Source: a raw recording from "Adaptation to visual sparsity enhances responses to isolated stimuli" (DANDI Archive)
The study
The authors image genetically targeted neurons of the motion-vision pathways in the optic lobe of living, head-fixed Drosophila shown light and dark patterns. They ask how ON (brightening) and OFF (darkening) pathway neurons adapt to stimulus sparsity, that is, whether contrast changes are rare and isolated or dense.

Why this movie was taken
It is one of many recordings across cell types and flies, not chosen for what it shows. A SPARC-labelled subset of direction-selective T4/T5 neurons expresses GCaMP6f (brighter = more calcium) in a 2-7-day-old female (nSyb-PhiC31_+;R59E08_SPARC-I-GC6f;R42F06_+). Top: background-subtracted fluorescence. Bottom: change from each pixel's clip median (grey none, white brighter, black dimmer). One optical plane; one minute starting 9.1 min into a 17 min recording; 195 frames, four raw frames averaged each, about 0.31 s apart at the stated 13 frames/s (the file also carries a conflicting rate of 3). Smoothed, fixed contrast; no scale. Stimulus identity and timing are not recorded. Speckle is photon noise; paired black and white edges may be tissue motion; faint stripes may be stray stimulus light. Orientation may be rotated or mirrored.

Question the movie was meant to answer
When, where and how strongly does calcium change in individual labelled T4/T5 neurons during visual stimulation?

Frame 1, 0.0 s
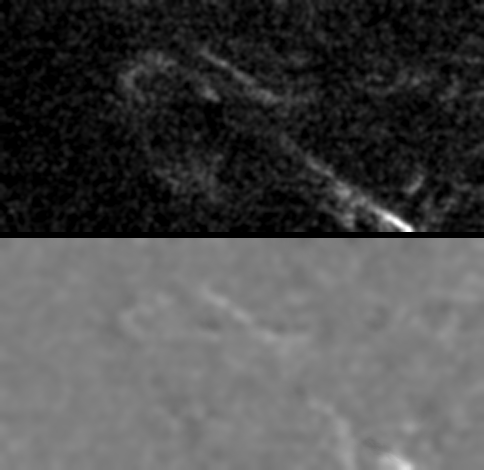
T4 and T5 neurons are the fly's first strongly direction-selective cells. From other work, T4 dendrites in the medulla compare ON inputs from neighbouring points in visual space, T5 dendrites in the lobula do the same for OFF inputs, and their axons carry the result to one of four lobula plate layers, each tuned to a different motion direction. Preferred motion depolarises the cell, and calcium entering through voltage-gated channels makes GCaMP6f brighter. SPARC labels only a subset of cells, so single neurites can be followed; the study asks how their responses adapt when contrast changes are rare or dense.

At this moment most of the labelled tissue is near resting calcium: a curved process and a diffuse, arbor-like patch are barely above background. The strongest signal lies along thin, straight neurites, probably axons or connecting fibres, though this plane alone does not identify the compartment or separate T4 from T5. These neurites, especially the bright segment cut off at the edge of the field, sit somewhat above their own clip median, which could mean modestly raised calcium. Dark flanks beside some of them suggest a slight tissue shift instead, and no strong response of a whole arbor is visible.

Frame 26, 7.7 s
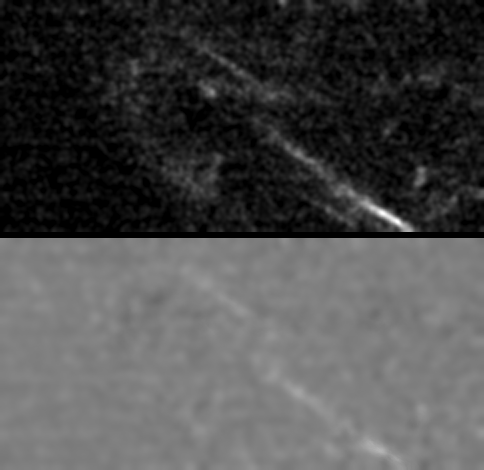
One short neurite beside the bright fibre flickers throughout these first seconds, so it gives no single calcium transient. It brightens to about twice its usual level at 1.8 s, fades by 2.8 s, is bright again at 3.1 s and strongest at 4.0 s, all but vanishes at 4.9 s and returns from 5.2 to 6.5 s before dimming by 7.7 s. GCaMP6f can rise and fall this fast, and repeated calcium entry, as motion crossing that cell's small receptive field could produce, is possible. But the neurite also bends, shifts and changes outline from one appearance to the next, as a thin process would when the brain carries it in and out of the imaging plane. Its loss at 4.9 s coincides with dimming of the long fibre, and at 5.2 s paired light and dark edges show the tissue displaced. Movement is the simpler reading.

The long fibre also rises modestly, near 1.8 s and 4 s, with no clear sequence along it. The curved process, its faint fibre and the diffuse arbor stay near baseline, so no labelled arbor shows a response.

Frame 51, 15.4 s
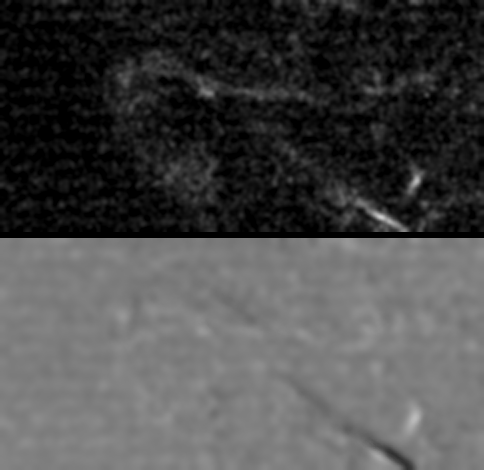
The labelled T4/T5 neurites show no clear calcium response in this interval; the brain probably moved, carrying different thin neurites in and out of the imaging plane. The long fibre falls below its median from 8.6 s, is weakest near 11.7 s and partly recovers from 12.3 s, within about half a second. Now a dark edge beside a paler one shows it displaced sideways. The upper oblique fibre, visible at 7.7 s and briefly at 14.2 s, has given way to a differently oriented fibre running from the curved process. Calcium cannot change a neurite's course, so these are probably separate neurites at different depths. The diffuse arbor stays fairly steady, arguing against a general loss of signal and fitting a thicker structure that tolerates small depth shifts.

The short neurite, mostly dim from 8.9 to 14.2 s, is bright again; renewed calcium entry is possible, but it brightens as the tissue shifts. Faint stripes, possibly stray stimulus light, grow stronger from about 9 s, so the visual stimulus may have changed then (a guess), yet no labelled arbor brightens with them.

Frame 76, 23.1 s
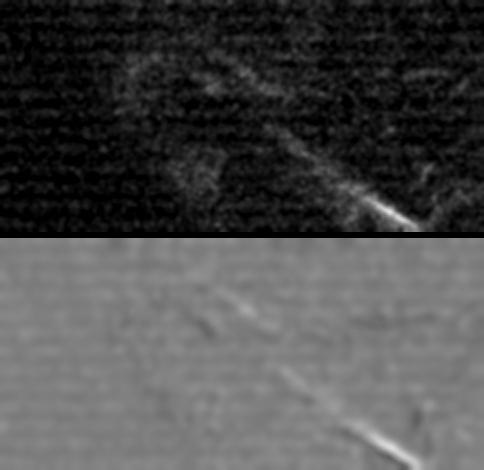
The labelled T4/T5 fibres still give no calcium event that can be separated from brain movement. The long fibre gains signal by 16.6 s, is strongest near 17.8 s, falls below its median at 20.6 s and is bright again at 23.1 s. At 17.8 s its brightest segment rises without an obvious dark flank, so a modest calcium rise in that axon or connecting fibre is possible, but a thin neurite moving into better focus would look the same.

Depth change has independent support: the fibre running from the curved process is gone at 16.6 s, when the upper oblique fibre returns, and the oblique one then fades and reappears at 23.1 s. The short neurite dims as the long fibre brightens, partly returns at 19.1 s, and now lies displaced, with a dark edge where it usually sits, so its brightness again follows position and focus. The diffuse arbor stays near baseline, so no broad response is evident.

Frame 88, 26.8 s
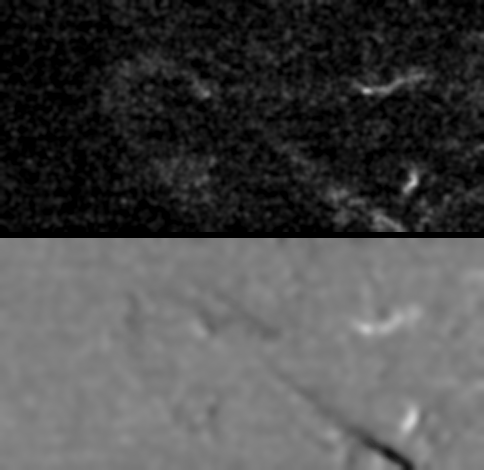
The brain probably shifted to a depth and position that brings different T4/T5 neurites into the imaging plane. The long fibre dims at 23.7 s, is bright at 24.3 and 24.9 s, then falls to well below its median by 26.8 s, while the upper oblique fibre disappears. A thin, curved neurite on the far side of the field, partly visible at 25.5 s and nearly absent at 26.2 s, now stands out sharply. The spot at the end of the curved process has moved sideways, leaving paired light and dark edges, and the diffuse arbor persists with a slight offset.

The short neurite is bright at 24.9 s, almost gone at 26.2 s and bright again now, but bent and displaced, so a different stretch of it may be in focus. At 24.9 s it was bright together with the long fibre, so the two do not simply alternate. Calcium entry into the short or curved neurite remains possible, but coincident displacement and loss elsewhere make it impossible to isolate.

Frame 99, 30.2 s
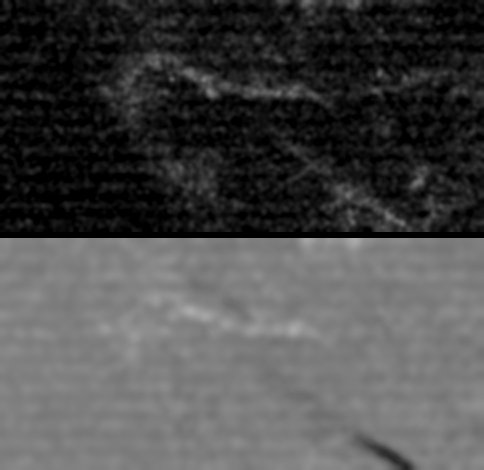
The curved process and its fibre show the first brightening that could be a calcium transient, within a brain that keeps moving between depths. At 29.8 s the fibre more than doubles within 0.3 s, to a level not reached earlier in the clip, and the curved process rises with it; both are already falling now. That time course suits GCaMP6f. The spot at the end of the curved process and the diffuse arbor do not brighten with them, so a general gain in light or focus is unlikely, though a local depth change is not excluded.

Movement is clear elsewhere. The far curved neurite is bright at 26.8, 28.0 and 29.5 s but faint at 27.4, 28.9 s and now. The short neurite is brightest at 29.5 s and much weaker 0.6 s later as the far neurite fades, which fits loss of focus; yet it was bright at 28.9 s without the far neurite, so it may span more depth or carry some calcium signal. Body or head-muscle movements often shift the brain in head-fixed flies, but the cause is not visible here. Faint stripes, possibly stimulus light, accompany bright and dim states alike, giving no clear link to a visual response.

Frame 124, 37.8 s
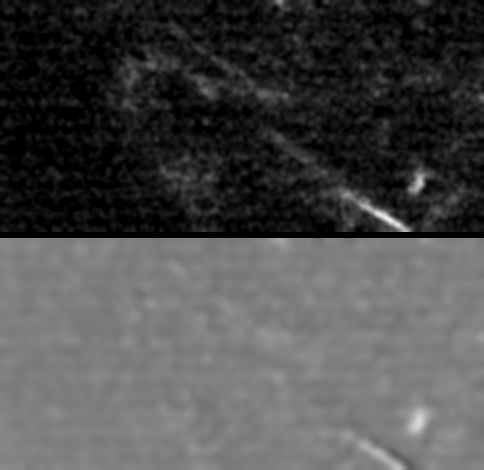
The curved process and its fibre brighten repeatedly in this interval, which could be repeated brief calcium entry on top of brain movement. The fibre rises modestly near 31.7 s, then to about twice its usual level at 33.2, 34.5 and 35.4 to 35.7 s, each time with the curved process, and falls back within about a second. At 34.5 s a far spot is bright with them, but at 33.2 s it is dim, so they do not always share focus. At 35.4 s the long fibre brightens too, while the diffuse arbor rises only slightly. By 36.6 s the curved process's fibre has vanished and the long fibre lies well below its median. Decay of GCaMP6f should return a neurite to its resting brightness, so a drop below the usual level, with recovery by 37.8 s, fits loss of focus for the long fibre.

The long fibre is now bright alongside the returned upper oblique fibre and the short neurite, whereas at 35.4 s it accompanied the curved process's fibre and the short neurite was faint. Movement between two depths is therefore too simple; sideways shift or tilt must contribute. The short neurite's strong signal might include calcium entry, but the plane changed at the same time.

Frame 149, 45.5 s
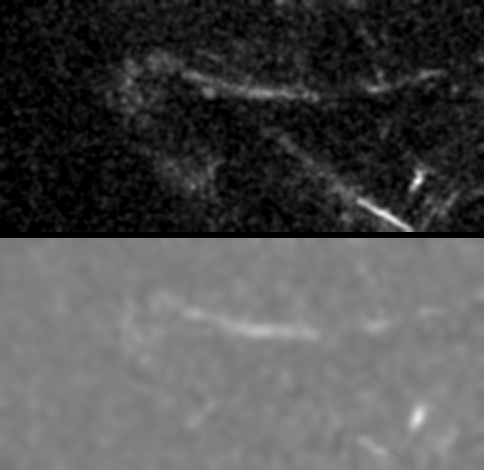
The curved process and its fibre brighten twice here, and now stand out as a better calcium candidate than the short neurite. The fibre and curved process are raised from 38.5 to 39.4 s, stay near baseline from 39.7 to 45.2 s, then the fibre more than doubles within 0.3 s now. It returns as the faint oblique fibre of 44.3 s is lost, so a change of plane may contribute, although the long fibre and the spot beside the fibre change little in that step.

The short neurite flickers: it reaches its peak for this interval at 38.2 s, is nearly lost at 40.0 s, returns from 40.6 to 41.2 s, is lost at 41.8 s, is bright from 43.1 to 44.3 s, dims at 44.9 s and is bright again now. Such on-and-off signal fits a thin process crossing the plane better than sustained calcium entry. A far neurite shows together with the fibre now, roughly in line beyond a gap, so they may be stretches of one neurite crossing the plane at a slant, although continuity is not visible. The faint stripes weaken after about 43 s, so the stimulus may have changed shortly before this rise (a guess).

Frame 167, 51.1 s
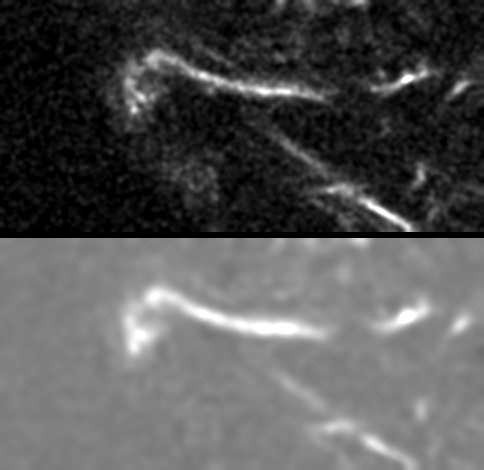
The T4/T5 neurite made of the curved process and its fibre has probably taken up calcium: it gives the strongest signal so far. The fibre is near its median at 46.5 s, stays at two to three times that level for most of 47.4 to 50.8 s, and then brightens about 2.7-fold within 0.3 s along its whole visible length, to about five times its usual level. The bend and curved process rise in the same step. In that step the long fibre, the diffuse arbor and the spot close beside the fibre hardly change, so neither more light nor a general gain in focus explains it. At 4.3 s these same neighbours looked much as they do now, yet the fibre was only a fifth as bright.

The plane did change slightly earlier: the far neurite and a branch beside the long fibre both appear at 50.5 s, two frames before the jump. The far neurite therefore does not rise with the fibre, and its brightening is no evidence that they belong to one cell. Whether preferred motion drove the rise is unknown.

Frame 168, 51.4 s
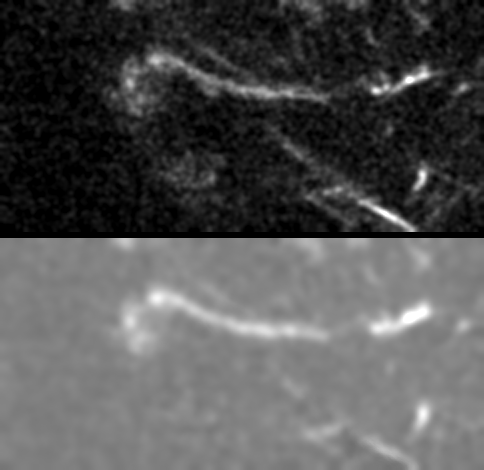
The neurite made of the curved process and its fibre dims by about a third within 0.3 s but remains about three times its usual brightness, and in nearly the same position. Falling calcium could do this, since GCaMP6f can fade noticeably in that time, but the far neurite does not follow: it brightens and its lit stretch extends back toward the fibre. The short neurite also regains signal, while the long fibre and its branch weaken. One shared calcium decay would not produce these opposite changes, so a slight tilt or depth shift probably causes much of this dip, although local calcium differences remain possible.

A very faint link now appears in the gap between fibre and far neurite, modestly supporting one slanting neurite. Movement thus rides on top of the raised signal without abolishing it: even dimmed, the neurite is brighter than at any time before the jump at 51.1 s. The diffuse arbor shows no clear response.

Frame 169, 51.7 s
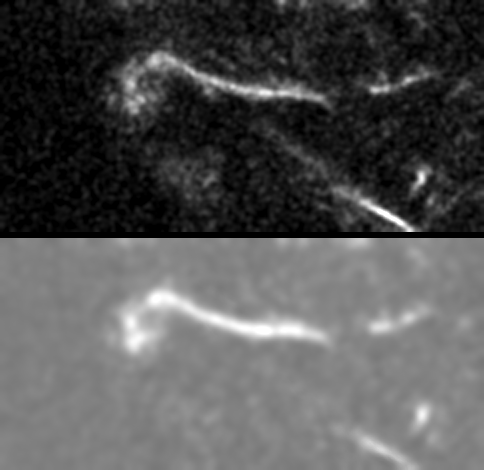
The neurite made of the curved process and its fibre regains its signal within 0.3 s, so the dip at 51.4 s was brief and probably came mostly from movement. The fibre brightens along its whole visible length, the curved process brightens with it, and neither moves much sideways. Over the same step the far neurite dims sharply, and the faint link across the gap disappears.

GCaMP6f can rise or fall this fast, but opposite changes in two stretches that may belong to one cell fit a slight tilt or depth shift better. The branch beside the long fibre and a thin neurite running next to the curved process's fibre also vanish, while the long fibre itself holds or gains signal.

The fibre has nevertheless stayed at three to five times its usual level since 51.1 s through these focus changes, so a calcium rise beneath them is probable. The diffuse arbor still shows no clear response.

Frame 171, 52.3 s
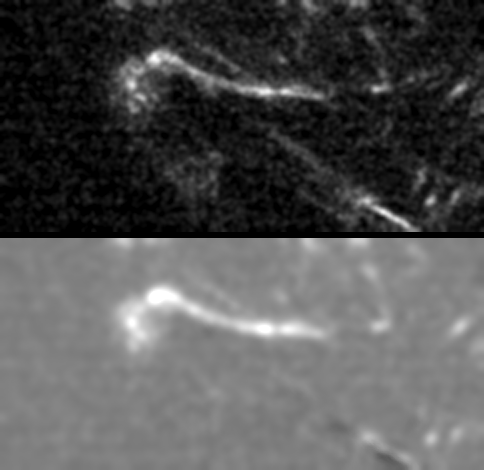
The neurite made of the curved process and its fibre holds its raised signal while the brain keeps moving around it. The fibre is strongest at 52.0 s and then dims and thins slightly, yet at 52.3 s it is still about four times its usual brightness, and the bend joining it to the curved process is brighter still. The rise has lasted over 1 s through several focus changes, which suggests sustained or repeated calcium entry. Better focus alone is a weaker explanation: this fibre was faint earlier in the clip when its neighbours looked much as they do now.

Movement is clear elsewhere. The far neurite loses its outer stretch, leaving a short stub from which a thin process now runs in another direction. The short neurite fades as two small spots beside it appear one after the other, probably other neurites cut across by the plane. The long fibre gains a dark edge, showing sideways displacement. The diffuse arbor stays near baseline, so no broad response accompanies the rise.

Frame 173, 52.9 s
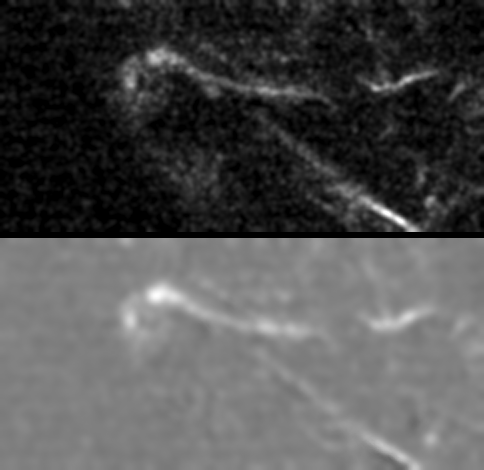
The neurite made of the curved process and its fibre is losing signal, through falling calcium, loss of focus or both. The fibre dims in two steps with little sideways movement and is still above its median. A gradual fade like this fits GCaMP6f decay after a calcium rise, and at 52.6 s the far neurite is also faint.

By 52.9 s, however, the far neurite has become bright along a longer stretch while the fibre dims further, much as at 51.4 s. That repeat favours a return to a similar depth or tilt. The match is incomplete, because the long fibre weakened then but now brightens along its visible length as its dark edge shrinks, suggesting that it is moving back into its usual position.

The fibre's faint tip now bends away from the far neurite, slightly weakening my 51.4 s suggestion that they form one neurite. The diffuse arbor shows no clear response.

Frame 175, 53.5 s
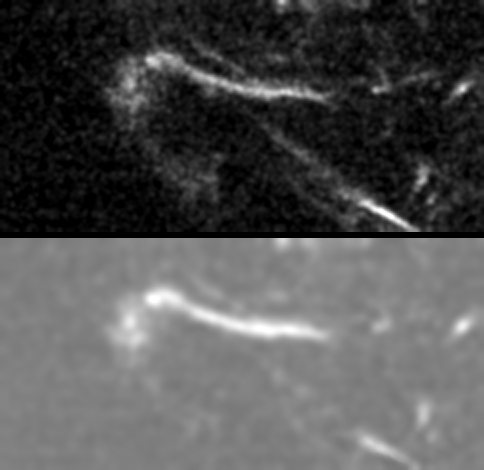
The neurite made of the curved process and its fibre regains signal in two steps, so the fade I took at 52.9 s as possible GCaMP6f decay was another brief dip, probably mostly a focus change. The fibre brightens along its whole length with little sideways movement, while the far neurite dims at 53.2 s and is reduced to a small stub by 53.5 s. This is the same reciprocal exchange that followed the 51.4 s dip, as expected if the brain rocks between two tilts or depths. Renewed calcium entry could add to the fibre's rise, but would not explain the far neurite's loss.

At 53.2 s a faint link again spans the gap, reviving the idea of one slanting neurite. The curved process also fills in over a broader area, which calcium or focus could produce. Elsewhere, a far spot and the short neurite strengthen as the long fibre's fainter stretch returns toward its median, and the diffuse arbor remains near baseline.

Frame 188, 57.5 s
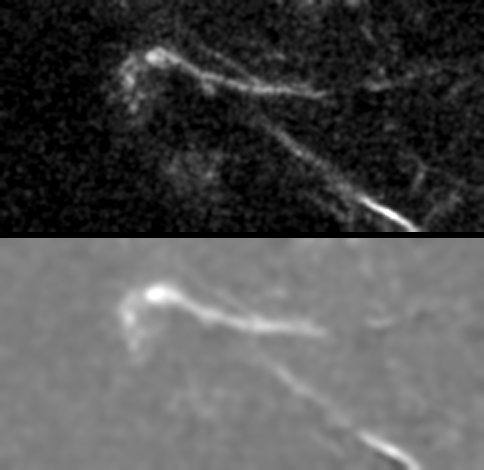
The neurite made of the curved process and its fibre has now stayed at more than twice its usual brightness for over 6 s, so calcium entry is probably sustained or repeated, since GCaMP6f fades within about a second. The fibre swings widely, with peaks near 54.5, 55.1 and 56.0 s and dips between them, while the bend at the curved process stays bright throughout. The far neurite strengthens at 54.2, 54.8 and 55.4 s as the fibre weakens, so part of this swing is focus. A lasting drift that merely holds the neurite in focus is less likely, because the long fibre, the arbor and the spot beside the fibre look much as they did early in the clip, when the fibre was faint.

From 56.0 s the fibre, bend and curved process all decline, the fibre losing about half its brightness by 57.5 s while the far neurite also weakens. This could be calcium falling, though a dark edge beside the long fibre's brightest segment shows displacement now. The short neurite, bright from 55.4 to 56.9 s, fades, and the diffuse arbor stays near baseline.

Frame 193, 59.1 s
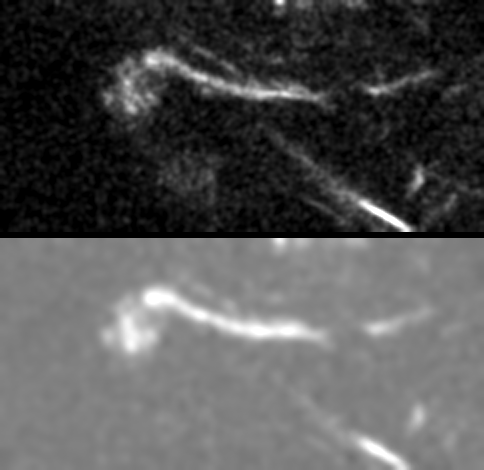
The neurite made of the curved process and its fibre probably gains calcium again at 59.1 s, a smaller step than the jump at 51.1 s. The fibre and curved process first go on fading to 58.2 s while a thin neurite alongside strengthens; even at this low the fibre is still about twice its usual brightness. It partly recovers at 58.5 s and dips at 58.8 s, which looks like more focus change. Within the next 0.3 s the fibre, bend and curved process all brighten, the fibre by about 1.7-fold, and the far neurite rises with them instead of dimming as in most earlier exchanges. The curved process's looped, arbor-like outline was already visible at 58.5 and 58.8 s, so much of it brightens in place, as calcium entry would predict.

Movement still contributes: a spot at the tissue edge appears abruptly, the long fibre's brightest segment gains slightly and its fainter stretch sinks toward its median. The short neurite had already returned at 58.8 s, before the jump. The diffuse arbor and the spot beside the fibre hardly change, arguing against a general increase in light or focus.

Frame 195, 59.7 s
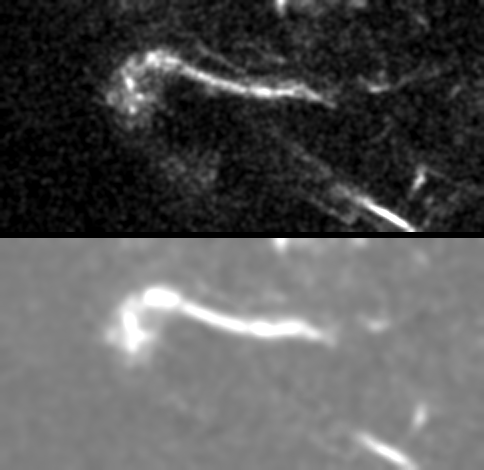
The neurite made of the curved process and its fibre ends the clip with its signal still raised, about five times its usual level, so its return to rest is not seen. The fibre and curved process dim slightly at 59.4 s, then brighten beyond their 59.1 s level by 59.7 s. Further calcium entry could do this, but the curved process also resolves into small bright spots, perhaps swellings of a terminal or fine dendritic branches, and the fibre's end takes a different course, as a change of focal plane would produce.

The far neurite, whose joint rise supported calcium at 59.1 s, loses its outer stretch by 59.4 s and stays weak as the fibre strengthens, which weakens that argument. The short neurite peaks at 59.4 s as the fibre dips, another opposed change. These last small steps cannot be separated from movement. The raised level beneath them can be, at least in part: the diffuse arbor and the spot beside the fibre stay close to their earlier brightness, so this one neurite probably holds more calcium than it did in the first half of the clip.

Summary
T4 and T5 neurons compute motion direction: from other work, T4 cells respond to moving brightness increments and T5 cells to decrements (PMC5582866), and preferred motion depolarises the cell and admits calcium, which GCaMP6f reports. Here, a few SPARC-labelled neurites appear, but compartment and T4/T5 identity remain unresolved. In the first 25 s the long fibre is brightest, the curved process and its fibre stay faint, and a short neurite flickers as brain movement carries it through the plane. Movement exchanges thin neurites throughout; at 26.8 s the far neurite appears sharply as the long fibre falls below its median. From 29.8 s the curved process and its fibre brighten together in brief steps (33.2, 34.5, 35.7, 38.5–39.4 s), and from 45.5 s more often. At 51.1 s they jump about 2.7-fold within 0.3 s, and stay at two to six times the fibre's usual level to the end, with dips at 51.4, 52.9 and 58.2 s. The far neurite had already brightened at 50.5 s. The diffuse arbor stays near baseline.

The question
The movie answers this partly: one neurite probably shows a strong, lasting calcium rise. When: brief rises from 29.8 s, then from 51.1 s to the end. Where: the curved process, the bend and the fibre, together. How strongly: compared with earlier frames in which the neighbouring neurites looked alike, the fibre is about 3.6 times, the bend 4.5 times and the curved process 3 times brighter, while the long fibre, the arbor and the spot beside the fibre change by about 10% or less. Focus alone therefore explains the lasting rise poorly. Frame-to-frame swings are less certain, because the far neurite often changes in the opposite direction. Without a calcium-independent reference or stimulus times, true response strength, direction preference and adaptation to sparsity cannot be measured. Uncertain frame rate also weakens decay arguments.

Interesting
1. The fibre and curved process stay raised for almost 9 s. In two other SPARC-labelled flies of this dataset, the largest rises last about 0.6 to 3.4 s at half height. Repeated motion responses, lasting depolarisation or cell stress could each explain this; a drift confined to this neurite is less likely (calcium moderately sure, cause unknown). Faint stripes, possibly stimulus light, are stronger from about 9 to 43 s, so the stimulus may have changed beforehand (a guess). A calcium-insensitive red protein, imaging several depths and logging the stimulus would separate these.

2. The curved process resolves into a looped outline with small bright spots at 51.1 and 59.7 s. These could be presynaptic swellings of a lobula plate terminal or fine dendritic branches (structure moderately sure, identity low). A z-stack of the same cell with a presynaptic marker such as Bruchpilot, plus tracing, would decide, and would show whether the far neurite belongs to it.

3. Neurites repeatedly exchange visibility, suggesting recurrent brain movement (fairly sure), perhaps from fly activity (a guess). In other work, behavioural state alters fly motion-sensitive neurons (PMC3411070), so movement and genuine modulation could coincide. Filming the fly while imaging a red reference, with and without visual stimuli, would test this.

